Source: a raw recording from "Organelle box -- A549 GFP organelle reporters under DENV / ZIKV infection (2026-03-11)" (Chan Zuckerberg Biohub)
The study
Live A549 human lung adenocarcinoma cells, each well carrying one of six GFP-tagged organelle markers, were imaged in 3D every 6 h on a spinning-disk confocal: two uninfected wells, one with dengue virus and one with Zika virus per marker.

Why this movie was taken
It is one of 17 uninfected control fields for this marker (wells A3 and B3), for comparison with 9 dengue and 9 Zika fields. This field is in well A3; no virus was added. Left panel: GFP-tagged PNPLA2, a marker for lipid droplets, as a maximum projection that may not span the whole cell depth. Right panel: label-free phase of the same field, one plane, reconstructed from brightfield. Four frames, at 0, 6, 12 and 18 h after filming began; 0.353 µm per pixel. GFP is reduced in size, with gamma 0.7 and fixed contrast, so the brightest parts can saturate. Bleaching, drift and focus are uncorrected. Cells can move, divide or detach unseen between frames. The field was not chosen for what it shows and may be uneventful.

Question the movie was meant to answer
Without virus, how do the PNPLA2-GFP signal (its brightness, pattern and cell-to-cell variation) and the cells' number, shape and position compare across 18 h, if they change at all?

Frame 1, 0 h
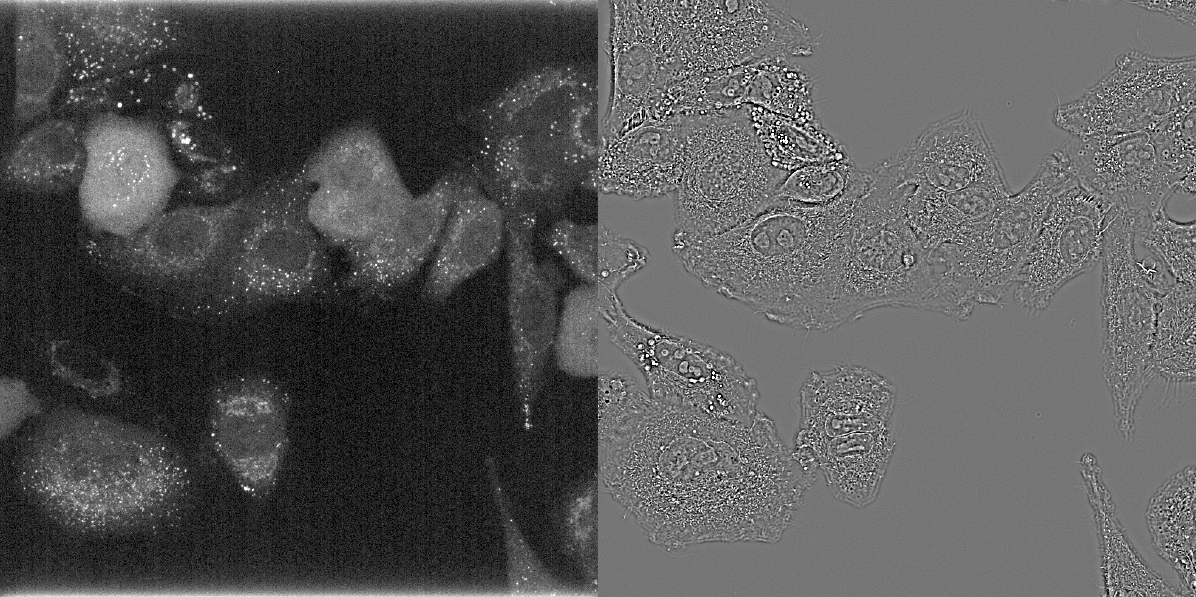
These A549 cells store fatty acids as triglyceride in lipid droplets: neutral-lipid cores wrapped in a phospholipid monolayer, which grow from the ER. PNPLA2 (ATGL) docks on that surface and performs the first step of triglyceride breakdown, releasing fatty acids for oxidation, membranes and signalling. In other work, its activator ABHD5, its inhibitor G0S2 and perilipins control its access and activity, so GFP here reports where the lipase is, not how fast it works. Flaviviruses are known to exploit droplet lipid; this virus-free field shows how much the marker and cells vary on their own over 18 h.

The culture is subconfluent, with spread cells in islands beside open substrate. PNPLA2 varies sharply between neighbours. Many cells are dim, with small perinuclear puncta, probably droplets, around a darker nucleus; a few are filled with diffuse signal, probably because high expression leaves much of the lipase off droplets. The brightest of these still carries about 25 small puncta, many arranged around its nucleus, so its droplets also hold lipase. A cluster near one island's edge carries larger, brighter puncta, and phase shows coarse granules there, consistent with heavier lipid storage. Below the central island, two nuclei with their own outlines and bar-like nucleoli lie flattened against each other, with PNPLA2 gathered on the outer side of each. They are probably sister cells that have recently divided and re-formed their nuclei, or one binucleate cell.

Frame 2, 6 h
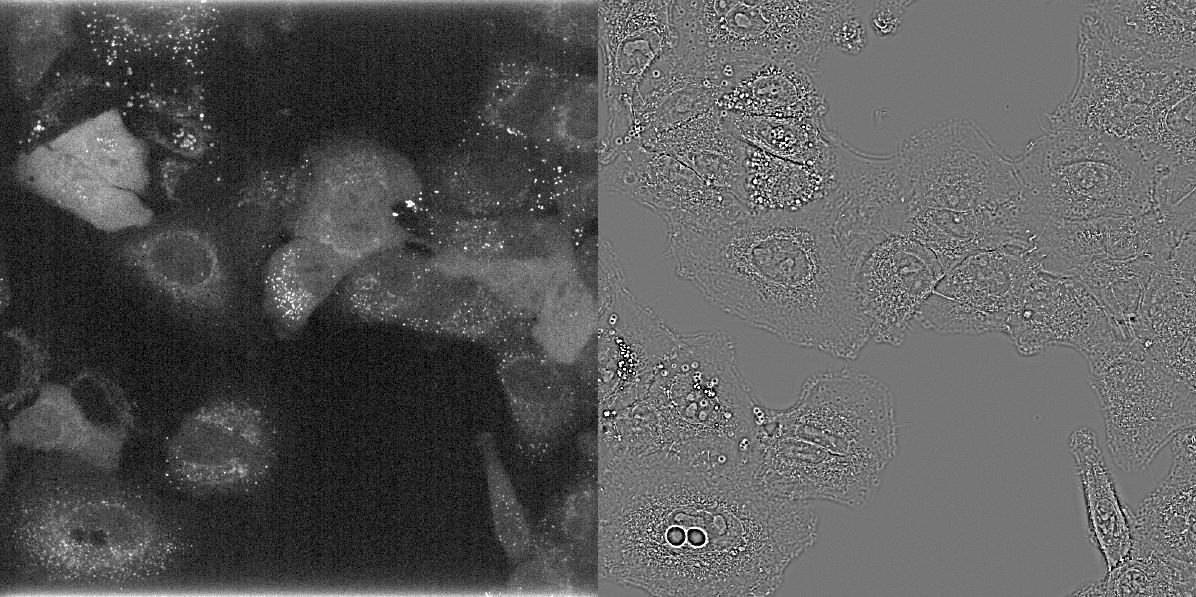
The cells spread and rearrange within their islands over these 6 h, raising the ground they cover from about 58% to 71%, and the narrow contact between the central and right-hand groups broadens into a more continuous sheet. Below them, a sharp border now runs between the two facing nuclei, and PNPLA2 still gathers on the outer side of each; this favours two sister cells that stay attached after an earlier division over one binucleate cell.

The brightest diffuse cell is replaced by two abutting, similarly bright cells separated by a cleft, whose nuclei face each other across it. Each holds about half of the summed PNPLA2 signal, and together they nearly match the single cell at 0 h, so they are probably daughters that shared its lipase, although the division itself fell between frames. In the central island, a cell combines diffuse lipase with dense puncta on one side of its nucleus, so a soluble pool and probable droplet binding can coexist.

The upper-left cluster stays packed with coarse granules, but PNPLA2 marks only some; the rest may be lipase-poor droplets or vacuoles. The big lower-left cell has gained two round bodies, each about 7 µm across, that exclude PNPLA2 and lack a bright rim; they are probably vacuoles rather than lipase-coated droplets, although objects resting on the cell are possible.

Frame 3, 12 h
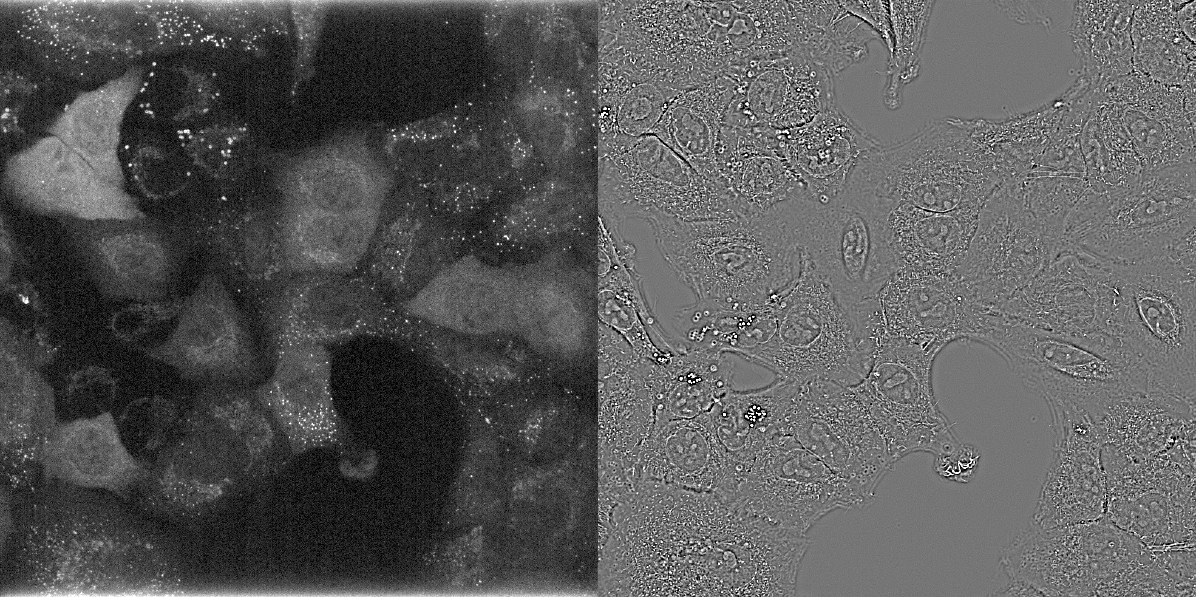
The cells have closed much of the open ground, covering about 84% of it against 71% at 6 h: the central and lower-left islands now meet around a small pocket, larger openings remain above and below, and more cells border one another. Migration and spreading probably did most of this; division may have added cells, but 6 h sampling hides it. The sister cells that faced each other below the central island are now part of this sheet, with rounder nuclei on either side of a distinct border and PNPLA2 still gathered at their far sides. A small, granular, rounded body at the new sheet edge carries weak PNPLA2, and could be a dying cell or a fragment.

The bright pair keeps its strong diffuse PNPLA2 and thin cleft, so high expression is stable, while its puncta are fewer, about 6 to 8 against 13 at 6 h. Just below the central island, a cell with diffuse lipase and puncta toward one end is probably the polarized cell from 6 h, now extended into the gap.

In the upper-left cluster, the packed granules have thinned, while dim cells beside the bright pair still hold large PNPLA2 puncta. Lipolysis, vacuole turnover, cell movement or focus could explain this. The two round bodies in the lower-left cell are gone, suggesting they were transient vacuoles, or objects that washed off.

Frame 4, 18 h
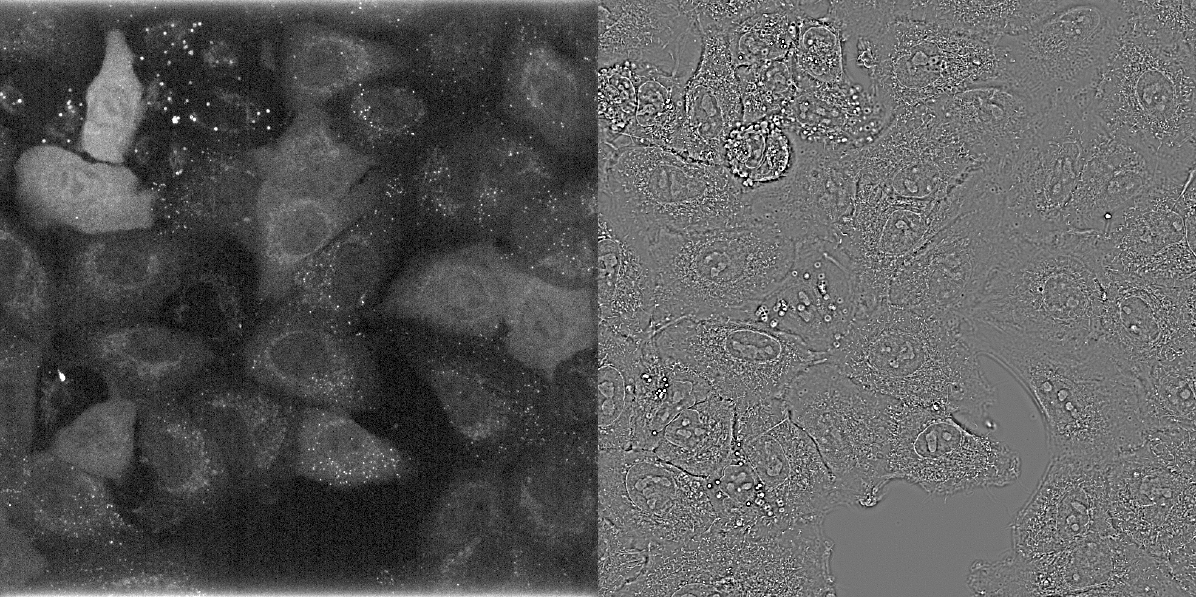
The cells now form a nearly continuous sheet over about 94% of the field: they cover most of the upper gap and the left one, leaving mainly a reduced opening below the central island. The likely polarized cell has apparently advanced into that opening, with PNPLA2 puncta still concentrated toward its free end. The small granular body is no longer beside it; a smaller granular clump at the sheet edge nearby could be its remnant.

The bright pair keeps its strong diffuse PNPLA2 while the cells reshape and their cleft widens, perhaps because adhesion loosens as they migrate, without much change in expression. A cleft also marks the border of the sister cells below the central island. Small bright puncta become sparser across the sheet, from about 15 to 11 per 1000 µm² of cell area, the right-hand cells included. Diffuse cells dim by only a few percent in this interval and the puncta are no more blurred, so bleaching or focus alone fits poorly; lipolysis or lipase release from droplets remains possible.

Large PNPLA2 puncta persist in the upper-left cluster, and coarse granules are conspicuous again, weakening my suggestion of sustained loss at 12 h. A compact, granule-packed cell there has little PNPLA2; it may be stressed, dying or rounding for division.

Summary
A549 cells store triglyceride in droplets, and PNPLA2 begins its breakdown from the droplet surface. GFP reports the lipase's location, not its activity. At 0 h the cells form islands covering about 58% of the field. Most show dim PNPLA2 with small puncta, probably droplets; a few are filled with diffuse lipase, perhaps because expression exceeds droplet binding. Two facing nuclei below the central island are probably recently divided sisters: a border is clear by 6 h, and they remain two neighbouring cells to 18 h. By 6 h two similarly bright cells replace the brightest diffuse cell, probably its daughters. By 12 h the islands meet, and by 18 h the sheet covers about 94%. Migration, spreading and probably unseen divisions fill the space.

The bright pair stays bright to 18 h, while its shape changes, its cleft widens and its puncta fall from about 25 in the single cell to almost none. Large puncta persist in the upper-left cluster throughout, but small puncta become sparser across the sheet. Two round bodies excluding PNPLA2 appear in one cell at 6 h and are gone at 12 h; they were probably transient vacuoles, though objects resting on the cell are possible.

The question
Partly answered. Cell-to-cell variation is the most stable feature: diffuse-bright, dim-punctate and large-puncta cells coexist in all four frames. Typical signal in cell-covered area barely changes. Bright puncta fall from about 24 to 11 per 1000 µm² of cell area; their total holds near 500 to 550 until 12 h, so spreading and new cell area account for much of the early fall, then drops to about 390 at 18 h. Three other uninfected fields also end with fewer per area (a fall of roughly 10 to 30%), so some decline is usual in controls, though it is stronger here. Diffuse cells dim by only about 10 to 15% over 18 h and are almost unsaturated, so bleaching is at most modest unless new synthesis hides it; lipolysis, release from droplets and cell turnover could contribute. Visible nuclei rise from roughly 25–30 to just over 40, and cells become more tightly bordered, with cover rising in every interval. Division and entry from outside cannot be separated at 6 h intervals. A few fields cannot give the full normal range, and PNPLA2 location does not measure lipid content.

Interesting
1. Some granule-packed cells, in the upper-left cluster and in the lower-left group, carry little matching PNPLA2 in several frames, the lower-left cells from 0 h onward. The granules could be lysosomes, vacuoles, lipase-poor droplets or lamellar bodies, which A549 cells form mainly after long differentiation culture (PMC5085087). The mismatch is fairly clear, though phase shows one plane; identity is uncertain. Stain with BODIPY, LysoTracker and an ABCA3 antibody.

2. A cell probably seen from 6 to 18 h keeps its puncta on one side, and at the later times toward the gap. Droplets may be positioned by the polarity of migration, perhaps supplying fatty acids locally; in migrating fly border cells droplets are polarized, and changing ATGL levels delays migration (PMC13539429). The asymmetry is clear, tracking is moderate and function is a guess. Image every 5–10 min with a microtubule marker, then disrupt transport or inhibit PNPLA2.

3. The bright pair stays closely matched from 6 to 18 h, with strong diffuse lipase and fewer and fewer puncta; at 6 h each cell holds about half of the single bright cell's summed signal. They may be daughters sharing an inherited expression state. Kinship is likely but unproven. Use lineage tracking, sorting by GFP and droplet staining to test inheritance and whether high lipase depletes droplets.

